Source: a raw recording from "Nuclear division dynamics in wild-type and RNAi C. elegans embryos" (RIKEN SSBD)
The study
A collection of 3D time-lapse DIC recordings of early C. elegans embryos, either wild type or with one gene silenced by RNAi, made to measure nuclear division dynamics.

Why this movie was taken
It is one recording of many, from an embryo after RNAi of cts-1 (T20G5.2), a gene annotated as a mitochondrial citrate synthase. The supplied set has another cts-1 RNAi recording and four wild-type (N2) ones. It was not chosen for what it shows and may be uneventful. Imaging is label-free DIC, so there is no fluorescent marker; contrast comes from refractive-index differences. The six panels are six focal planes of the same embryo, 3.5 µm apart, in reading order, so a nucleus can pass from one panel to the next. Scale 0.158 µm per pixel. There are 180 frames, 40 s apart, from 0 to 119.3 min; this is recording time, and time since fertilisation is not recorded. Anterior is not marked. Each frame was shrunk and divided by its median brightness, so overall brightness changes over time cannot be read. 22 frames are missing and appear black. How strongly the gene was silenced is not stated.

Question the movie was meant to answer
When and where do nuclei divide in this early embryo after cts-1 RNAi, and do the timing and arrangement of divisions differ from wild type?

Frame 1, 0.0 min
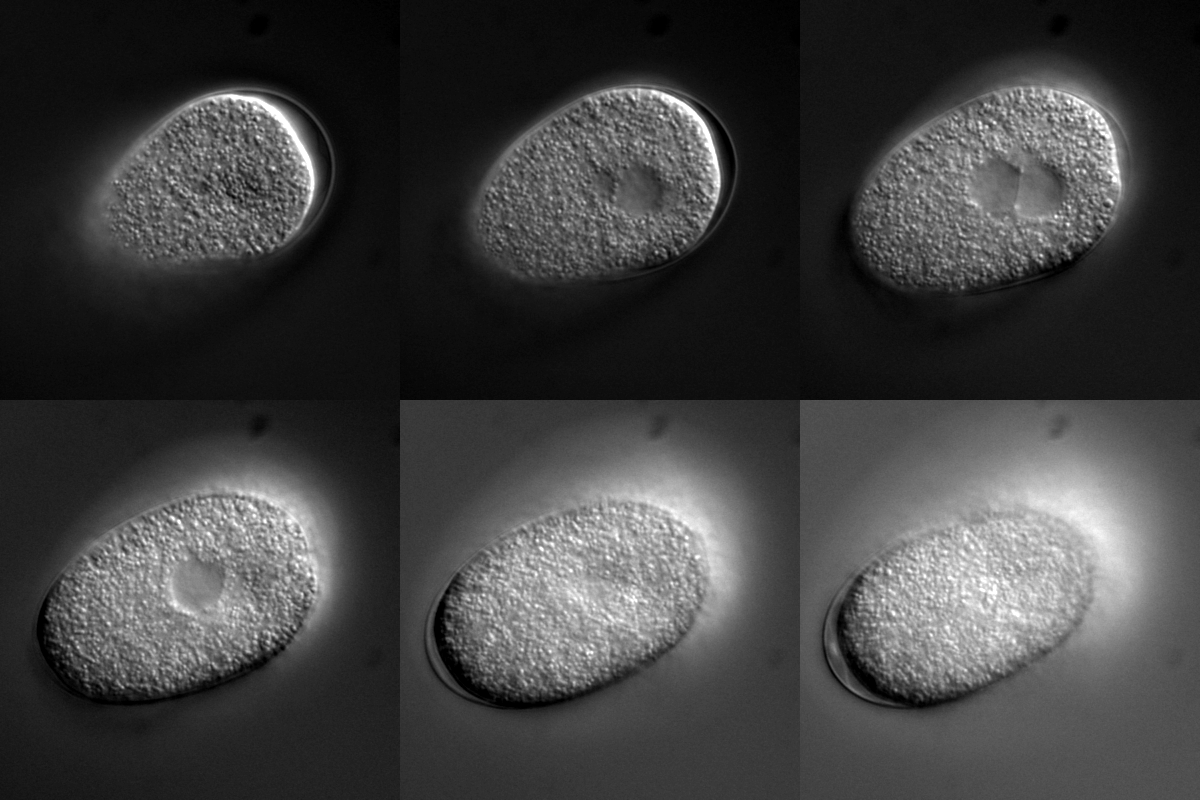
This is a one-cell *C. elegans* embryo at pronuclear meeting, before its first mitosis. Egg and sperm pronuclei already lie pressed together, visible as two smooth discs with a thin boundary between them in the third plane. Their envelopes appear intact, because yolk and other granules are still excluded, and no furrow divides the cytoplasm. The pair is tilted in depth: one pronucleus extends into the second plane, the other into the fourth.

In wild type, sperm-derived centrosomes nucleate microtubules, and dynein brings the pronuclei together in the posterior half. The complex then centres and rotates onto the long axis. PAR polarity shifts the spindle posteriorly, giving a larger AB cell and a smaller P1, and AB divides first. The pair here sits off-centre, so the nearer end is probably posterior; the first cleavage should test this.

The eggshell encloses the cell, with small gaps at both ends.

CTS-1 makes citrate from acetyl-CoA and oxaloacetate, feeding the TCA cycle and so mitochondrial ATP supply. The experiment asks whether depleting it slows or rearranges divisions, perhaps through limited energy for motors, spindle or cell cycle. Early embryos rely on maternal stores, so residual enzyme could mask an effect. Nothing in this frame is clearly abnormal.

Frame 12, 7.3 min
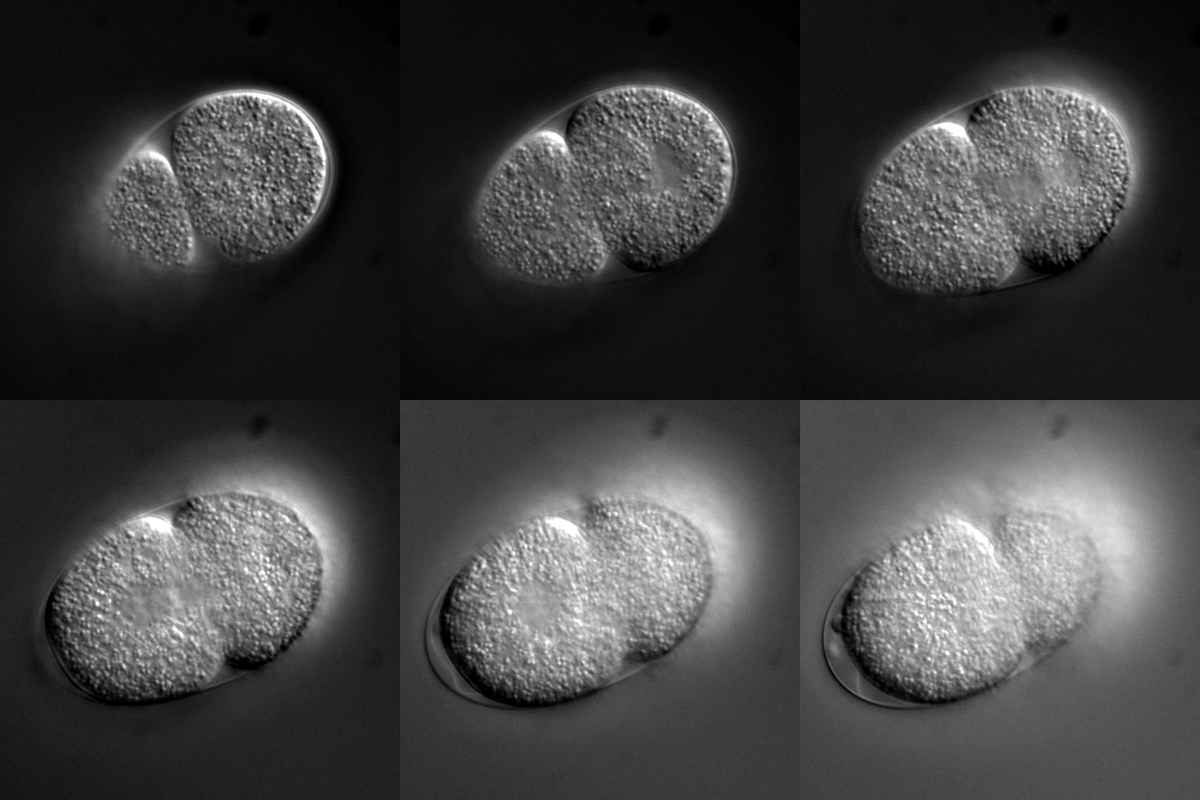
The embryo has gone through its first mitosis and is now dividing in two. The joined pronuclei first moved from their off-centre site toward the middle, and by 1.3–2.7 min the pair had turned from lying along the long axis to lying across it, which fits rotation of the centrosome axis onto the long axis. Dynein pulling on centrosomal microtubules probably drove both movements. Their outlines faded between about 2.7 and 4 min as the envelopes broke down and a clear spindle region took their place. By 6 min the spindle had lengthened, with a granule-free pole region toward each end, which fits anaphase. The furrow then cut in quickly, from no indentation at 6 min, through notches on both sides at 6.7 min, to deep ones at 7.3 min. Actomyosin constriction, positioned by asters and midzone, presumably drives it. Closure cannot be confirmed.

The division axis tilts in depth, so apparent cell sizes differ between planes and do not yet identify AB and P1. A small body in the opposite shell gap may be a polar body, weakly supporting the earlier posterior assignment.

Envelope breakdown to furrowing took roughly four minutes, close to published wild-type timing, so no clear delay is apparent after cts-1 RNAi.

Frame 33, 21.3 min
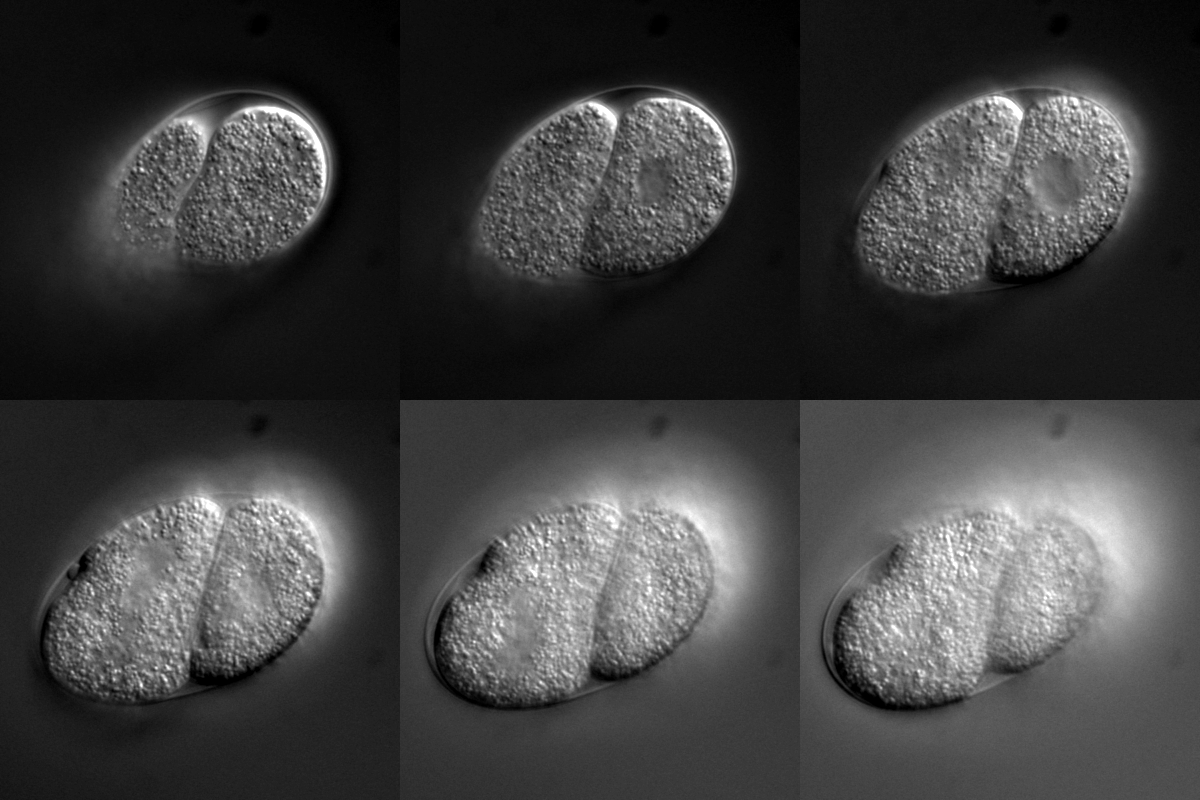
The embryo has completed its first cleavage and entered the second round of division asynchronously. By 9.3 min a continuous boundary separates the daughters and nuclei are re-forming. These round up by 12 min and enlarge through 16.7 min, as expected when chromatin decondenses and envelopes import protein during DNA replication.

The cell beside the probable polar body divides first, so it is AB, confirming that the other cell, P1, is posterior. AB's nucleus is intact at 16.7 min; by 21.3 min granule-poor spindle or pole regions replace it, AB has lengthened roughly transversely, and its anterior side is indented, fitting anaphase with early furrowing. Its elongation probably pushes on P1 and reverses the slant of their contact.

P1 keeps a visible nucleus. In wild type, PAR-dependent differences in mitotic regulators and stronger checkpoint signalling delay P1 by about two minutes. Both this order and AB's timing look broadly normal, giving no clear cts-1 RNAi delay yet.

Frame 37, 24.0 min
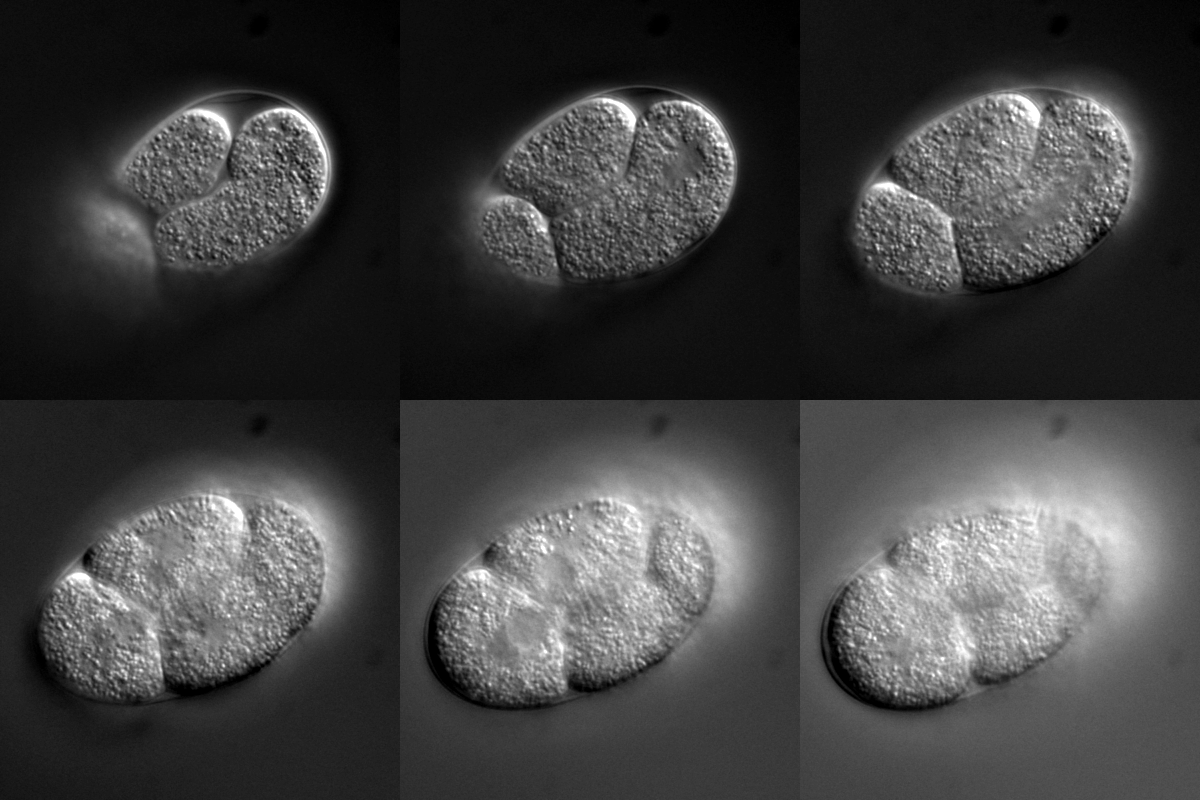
AB completes its visible cleavage while P1 passes through mitosis behind it. AB's anterior notch deepens at 22.0 min, and by 23.3 min a boundary separates the daughters across several planes. The end cell is ABa; the one squeezed toward P1 is ABp. Smooth patches in both suggest re-forming nuclei, though asters also exclude granules.

P1's nucleus loses its sharp outline between 21.3 and 22.7 min as its envelope breaks down. A long granule-poor band then spans the cell obliquely, with a separate clear patch near its posterior end at 24.0 min, fitting anaphase. P1 bends around ABp, and the indentation in the deeper planes may include an early furrow, but ABp pushing in could also produce it.

In wild type, P1's spindle rotates toward the long axis, partitioning germline determinants into P2; together with skewed AB division, this yields the rhomboid four-cell arrangement. The oblique layout and P1's lag of roughly 2–3 minutes look normal, giving no evidence of an energy-limited delay.

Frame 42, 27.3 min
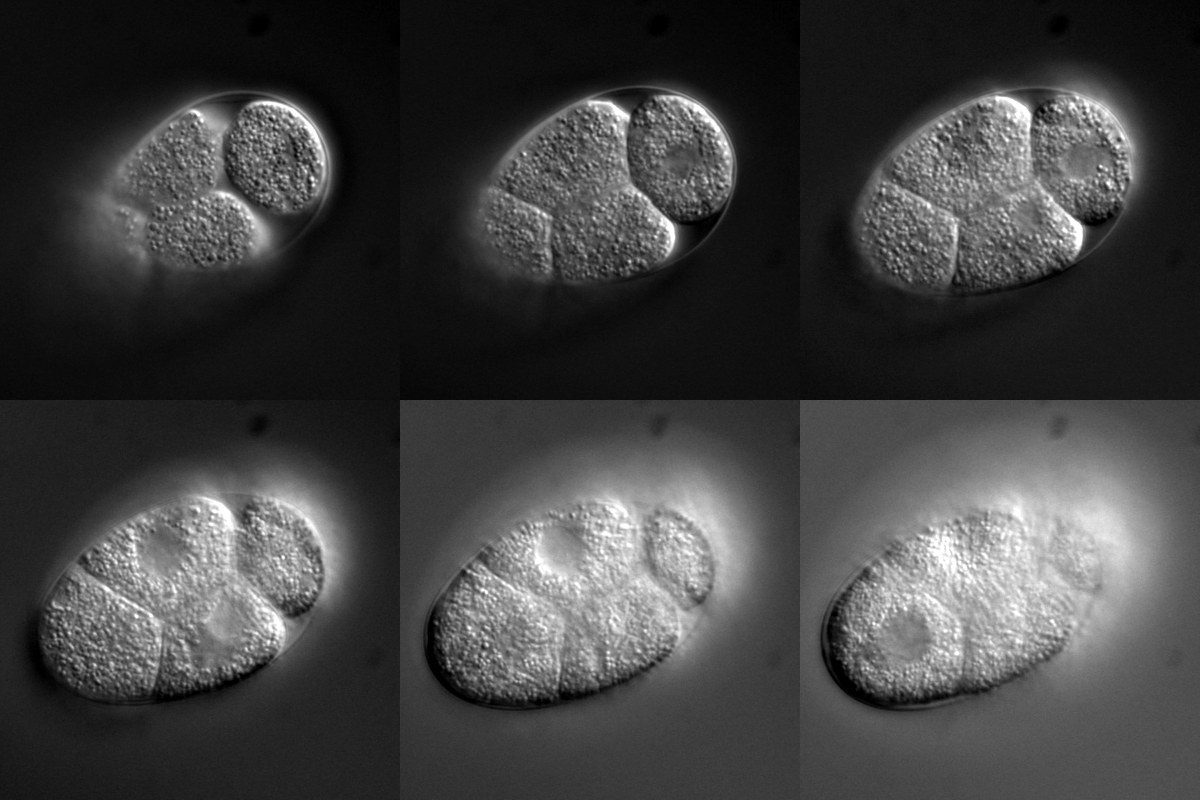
P1 divides into EMS and P2, completing the four-cell embryo, and all four cells return to interphase. P1 is still one bent cell in the upper planes at 24.0 min, but by 24.7 min a deep cleft separates its daughters, so the furrow ingresses within about 40 s. A granule-poor bridge still interrupts the boundary in the third plane, probably spindle midzone; by 27.3 min the boundary is continuous.

Distinct round nuclei are now visible in P2, EMS, ABp and ABa, as expected when envelopes reseal and chromatin decondenses. ABa's nucleus has moved one plane deeper, away from the division site. The notch between ABa and ABp has shallowed and their contact has flattened, probably through cortical relaxation and cadherin adhesion.

ABp and EMS meet centrally, separating ABa from P2, so ABp marks dorsal and EMS ventral. In wild type, this arrangement lets P2 signal through Notch to ABp and Wnt to EMS. The geometry looks normal after cts-1 RNAi; signalling itself is not visible.

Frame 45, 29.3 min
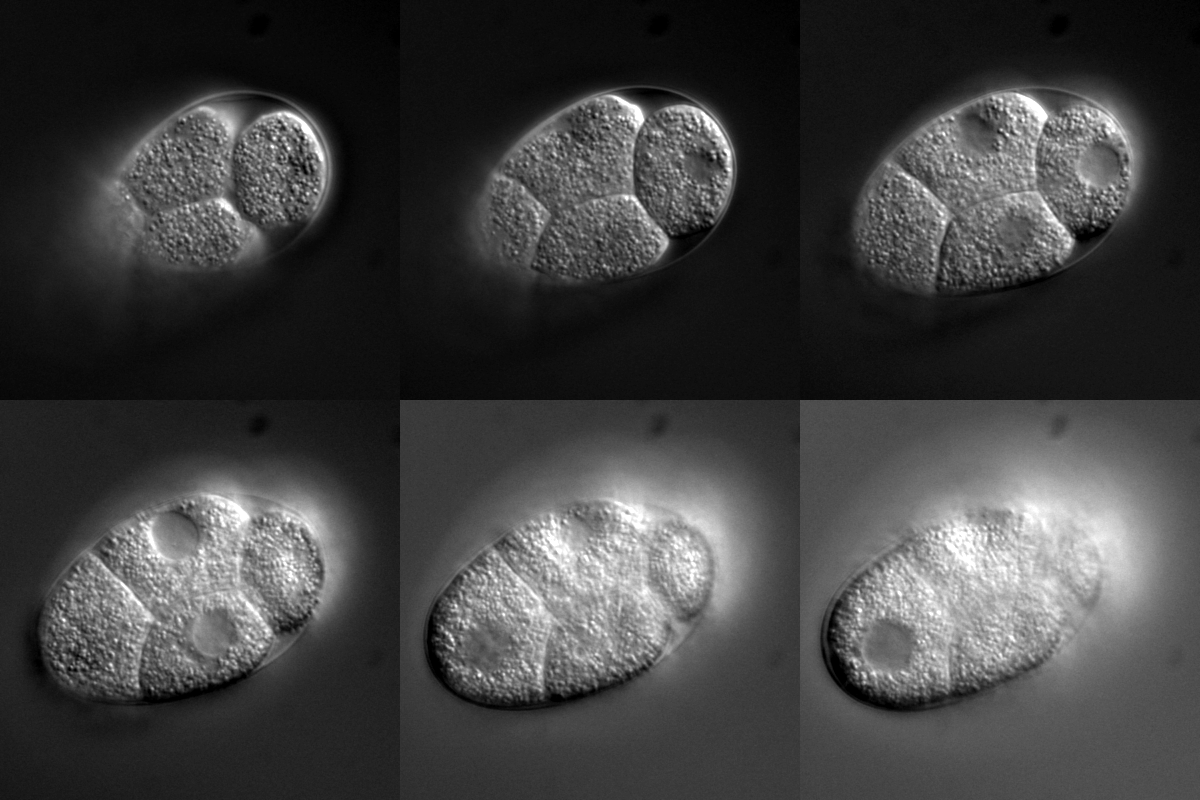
All four cells remain in interphase, their nuclei rounding up and moving within cells that are relaxing after division. ABp's nucleus becomes a sharply bounded disc and shifts by about a plane, from deeper focus at 27.3 min to the middle planes, while drifting toward the dorsal shell. Microtubule–dynein pulling on its centrosomes could move it; displacement of the whole cell may contribute. P2's nucleus is now clearest in the third plane and slightly nearer the posterior cortex. No envelope breaks down.

Contacts also remodel. P2 loses its rounded shape and flattens against ABp, and a distinct ABp–EMS boundary, indistinct at 27.3 min, crosses the upper planes by 28.7 min. These cells are not sisters, so that boundary probably tilted into focus rather than formed anew. Falling cortical tension with cadherin adhesion probably drives this compaction, and the broad P2–ABp contact would support Notch signalling. Nothing yet suggests a cts-1 defect.

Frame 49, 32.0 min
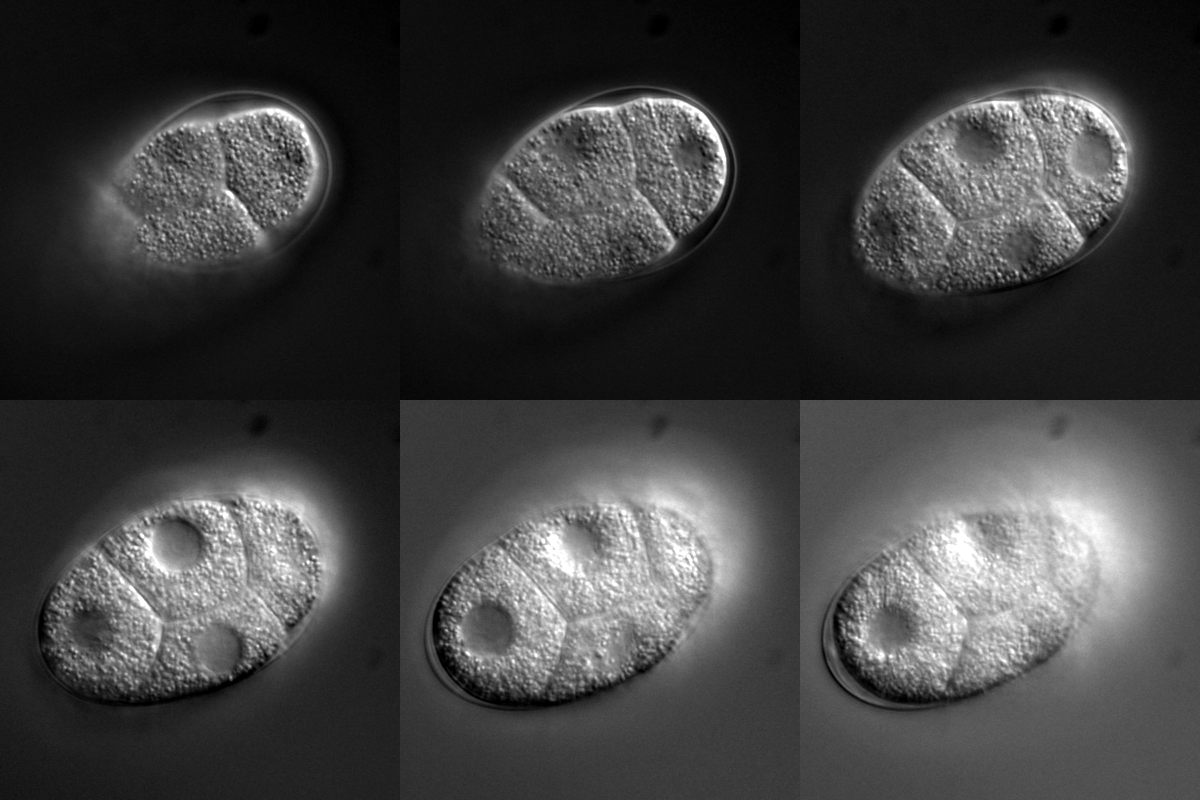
The four cells remain in interphase and keep compacting, and ABa's nucleus moves back toward the middle of the embryo. At 29.3 min that nucleus was sharpest in the deepest plane. By 30.7 min it is sharpest one plane up, and it then stays there. EMS's and P2's nuclei hold their focal levels, so this is not simple focus drift. Dynein pulling on centrosomal microtubules probably recentres it as ABa changes shape, although ABa itself could also be tilting. ABp's nucleus is now a large, sharply bounded disc, and every nucleus keeps its envelope.

P2 flattens further: its corners beside ABp and EMS fill in, and its contact with EMS lengthens in the upper planes. Meanwhile a crescent of space opens between ABa and the anterior shell. The cells therefore probably pull together through adhesion and low cortical tension, redistributing the free space within the eggshell. The broader P2–EMS contact suits the Wnt signalling known from wild type. About nine minutes after AB divided, continued interphase does not yet suggest a cts-1 delay.

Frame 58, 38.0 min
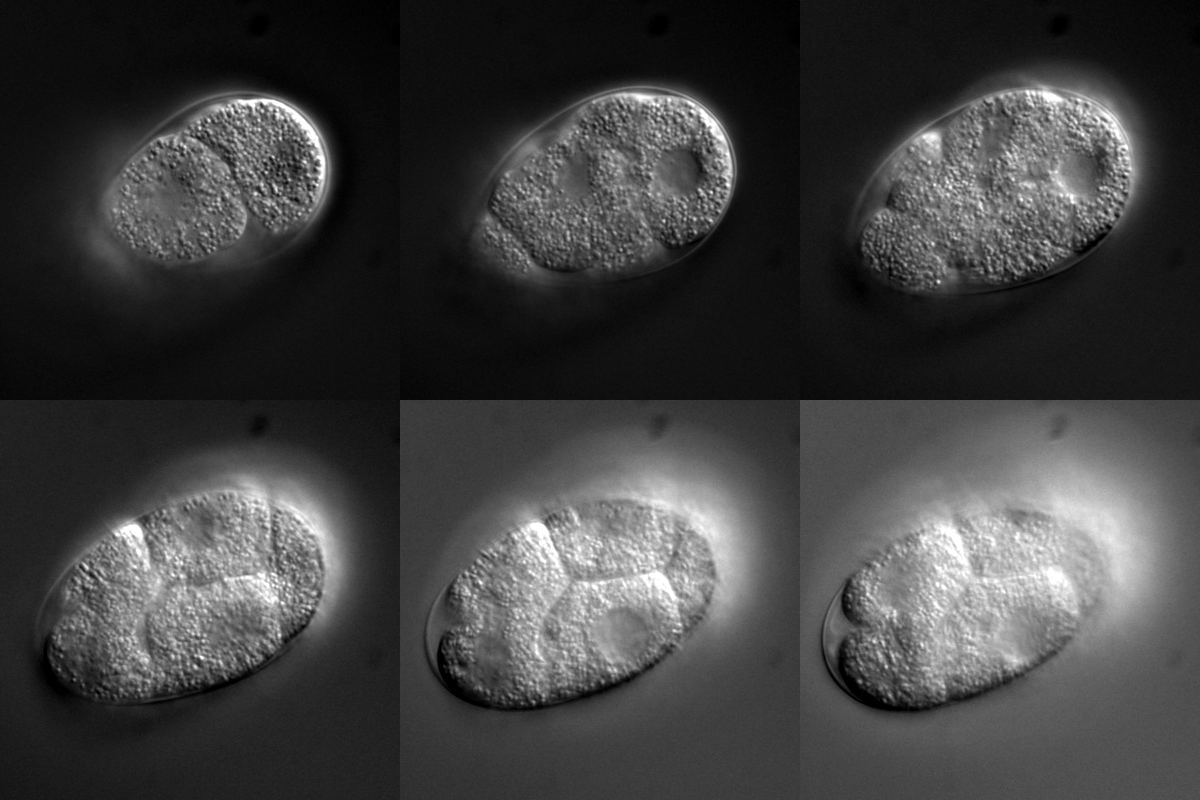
The two AB daughters enter mitosis nearly together and are dividing, while EMS and P2 stay in interphase or prophase. ABp's nucleus pinches and shrinks from 34.0 min and ABa's loses its round outline by 36.0 min, as expected when envelopes break down and spindles form. By 38.0 min a notch splits ABa's anterior side in the deeper planes, marking its cleavage furrow. ABp extends from the dorsal, deeper planes to a rounded lobe in the shallowest plane, so its division axis is probably tilted in depth; its furrow is not clearly resolved.

EMS's nucleus, still intact, passes about one plane deeper while ABp occupies the shallow space above it. Elongating AB spindles probably push EMS aside and roll the embryo about its long axis; in wild type these divisions are roughly left–right.

AB-daughter cleavage comes about 16 minutes after AB's, with EMS and P2 later, which is the wild-type order. The same interval is roughly 13–15 minutes in the N2 recordings, so this cycle is slightly long; a difference this small in one embryo cannot yet be pinned on cts-1.

